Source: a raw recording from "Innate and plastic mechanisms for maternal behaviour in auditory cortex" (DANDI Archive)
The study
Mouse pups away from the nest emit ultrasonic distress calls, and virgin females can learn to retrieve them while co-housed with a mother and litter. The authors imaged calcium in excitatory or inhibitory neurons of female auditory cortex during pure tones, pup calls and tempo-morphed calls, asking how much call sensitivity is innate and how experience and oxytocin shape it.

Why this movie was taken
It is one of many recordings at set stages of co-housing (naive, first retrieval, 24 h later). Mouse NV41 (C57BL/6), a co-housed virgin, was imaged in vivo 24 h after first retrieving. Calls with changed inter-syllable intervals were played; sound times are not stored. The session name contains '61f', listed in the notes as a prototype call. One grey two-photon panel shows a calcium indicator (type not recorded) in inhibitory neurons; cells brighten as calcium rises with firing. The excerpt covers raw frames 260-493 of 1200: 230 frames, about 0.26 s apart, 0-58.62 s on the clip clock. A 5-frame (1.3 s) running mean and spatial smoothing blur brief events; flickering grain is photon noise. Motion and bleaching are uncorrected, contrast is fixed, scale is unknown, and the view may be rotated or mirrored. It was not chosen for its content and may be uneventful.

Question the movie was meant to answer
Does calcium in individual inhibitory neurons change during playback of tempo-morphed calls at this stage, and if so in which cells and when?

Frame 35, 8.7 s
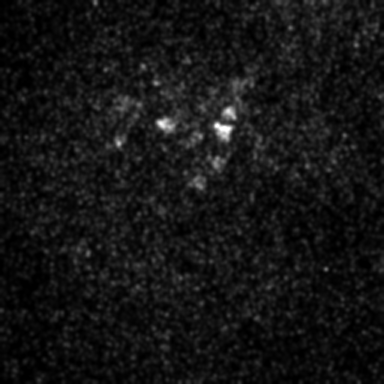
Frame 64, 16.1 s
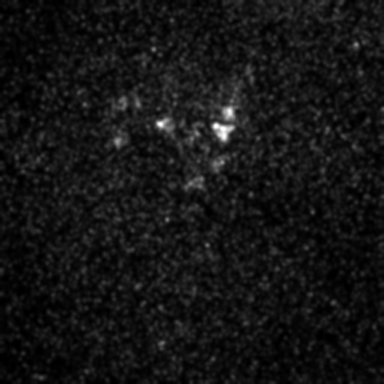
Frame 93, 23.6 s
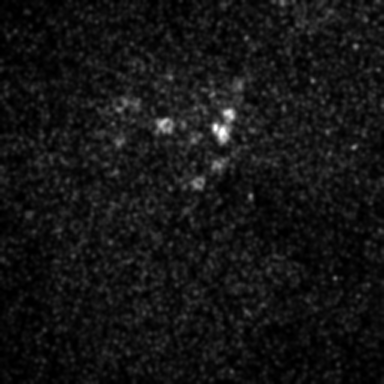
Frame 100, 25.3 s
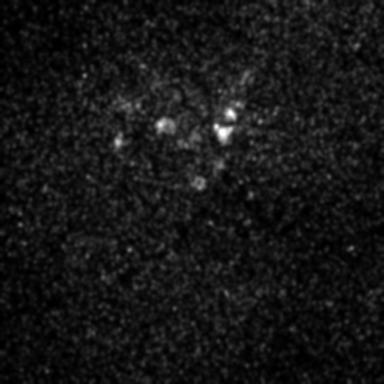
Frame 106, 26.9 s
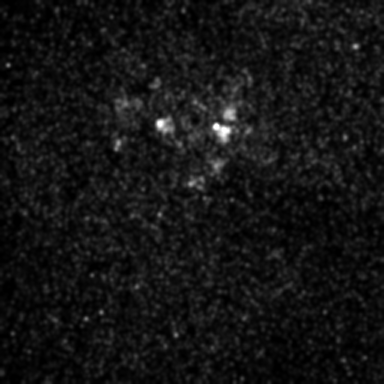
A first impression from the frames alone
One dim inhibitory neuron shows repeated brief calcium rises while its bright neighbours stay steady. Seen: this cell is almost invisible at rest, becomes a compact soma near 1.5-3.3 s, 33 s, 36.6 s and 55 s, and fades each time without moving. Known: a quick rise and slower fall fit spikes followed by calcium clearance. Inference: a low-baseline cell with sparse firing, in contrast to the steady bright cells, so the resting-bright cells may not be the informative ones. The first event is the largest and later ones are about half its size or less, which could reflect adaptation, different call tempos, or chance.

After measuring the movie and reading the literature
A dim inhibitory neuron flashes, calls or tones
In a mouse that had recently learned to fetch pups, one faint inhibitory neuron in the hearing part of the brain brightened clearly three times in a minute, but it also did so in a recording made with plain tones, and without sound times the flashes cannot be tied to the pup calls.

First, what could not be tested: there are no raw unaveraged frames, no structural channel and no sound times, so neither the spiking origin nor the cause of these flashes can be proved here.

Inhibitory neurons of auditory cortex differ widely in firing rate, and a rarely firing cell should be near-invisible in a calcium movie until it is active. The reader picked such a cell. All four named brightenings are in the pixels. Three of the four (2.6, 33.8, 55.0 s) pass the stricter threshold of four low-side SD; 36.9 s falls just short. They last 7-13 averaged frames, against five for one noisy raw frame, and keep a fixed soma-sized footprint.

Could averaging or excerpting have made them? The 1.3 s running mean stretches and rounds them, so kinetics are lost: rise and fall look equal, and 'quick rise, slower fall' is not seen. It cannot turn one bad frame into an 8-13 frame event, but it could make the small 5-frame bumps, which I do not count. The excerpt starts at raw frame 260, so its first event is not the recording's first, and adaptation is unsupported. Display clipping affects 12-15% of samples in the two brightest regions and helps them look steady.

Is it focus? Small y excursions begin near 2.6 and 55.0 s, the trace correlates weakly with y shift in both movies (-0.31, -0.23), and at 36.9 s other cells rise while the template match is lowest. Yet the match is ordinary at the three firm events, and neighbours plus shifts have no held-out predictive power. I give about 80% to calcium rises for those three and 55% for 36.9 s; pure z-motion is not excluded.

The useful comparison is the same cell in the pure-tone recording (field alignment r = 0.97). It has one firm event at 42.0 s, one borderline at 36.4 s, and one at 57.9 s that I discard because the template match drops. So flashing does not require morphed calls; whether any flash is evoked is open. This is one cell in two movies of one mouse.

It is not unique: left, low, right and upper-left regions also pass the same threshold. Nor are bright cells uninformative as a rule: baseline did not predict transients in five of five movies, and the isolated bright cell itself has a 5.1 SD peak in the tone movie.

The source paper could not be opened. Low, variable firing of A1 inhibitory cells (PMC4460767) and sparse responses differing between neighbours (PMC5830453) are in print. What remains is one more example.

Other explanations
1) Focus or z-motion, about 15% for the firm events. For: the shift and neighbour observations above; 36.9 s has the lowest template match (0.908; mean 0.919, SD 0.007) with left, low and right regions up 1.2-2.2 SD; in the tone movie 57.9 s has match 0.924, two SD low, the low cell up 4.7 SD and the bright cell down 1.9 SD. Against: match at 2.6, 33.8, 55.0 s is 0.917, 0.924, 0.914; larger shifts at 5-7 s give only a small bump; negative held-out R2. In-sample R2 was 0.25 from neighbours and shifts, 0.14 from shifts alone, so a minor motion share is possible, and z-motion without lateral shift is not excluded. 2) Noise or one bad raw frame: rejected for the main events by duration; not for the small bumps, three of which last exactly 5 frames. 3) Sound-evoked response: about 25% that some events are evoked; untestable (no sound times; no clear period). 4) Adaptation or tempo-dependent size: no support; order versus size rho = -0.09, n = 6, too few to exclude; the excerpt starts at raw frame 260. 5) 'Resting-bright cells are uninformative': not supported; baseline versus largest deviation/noise rho -0.09 to 0.13, p > 0.5 in 5 of 5 movies (two mice), versus skew rho -0.25 to 0.06, p > 0.28. A null result over regions that include non-somatic spots, so weak.

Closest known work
Nearest opened: PMC4460767. Mouse A1 VIP cells fire spontaneously at 0.85 +/- 0.78 Hz, PV cells at 4.2 +/- 3.7 Hz. Same: low and variable firing among inhibitory cells. Differs: anaesthetised loose-patch recording, no calcium, no pup calls, subtype known. PMC5830453 (opened in passages): A1 responses to natural sounds can be sparse and vary widely even for neighbouring neurons and within molecular subtypes; differs in Fos-tagged cells and patch recording. PMC8387235 (opened in passages): co-housed virgins, auditory cortex units and photometry; no single inhibitory cells. PMC9699699 (abstract only): GCaMP toxicity; not tested here. What is left as new: nothing beyond one more example cell, in a co-housed virgin.

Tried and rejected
Neuropil as cause (r 0.10, a check, though +1.9 SD at 36.9 s); prediction from other cells and shifts (held-out R2 negative in both movies); periodic driving (no clear peak); partner cells (main: best r 0.30 with right cell, p = 0.08; tones: diffuse cell r 0.25, p = 0.049, uncorrected); dim-cells-are-active rule (none in 5 movies); duplicated frames (none). Raw-frame reconstruction of events 2-4 was unstable because it assumes a flat start, so only the first event's sequence was used.

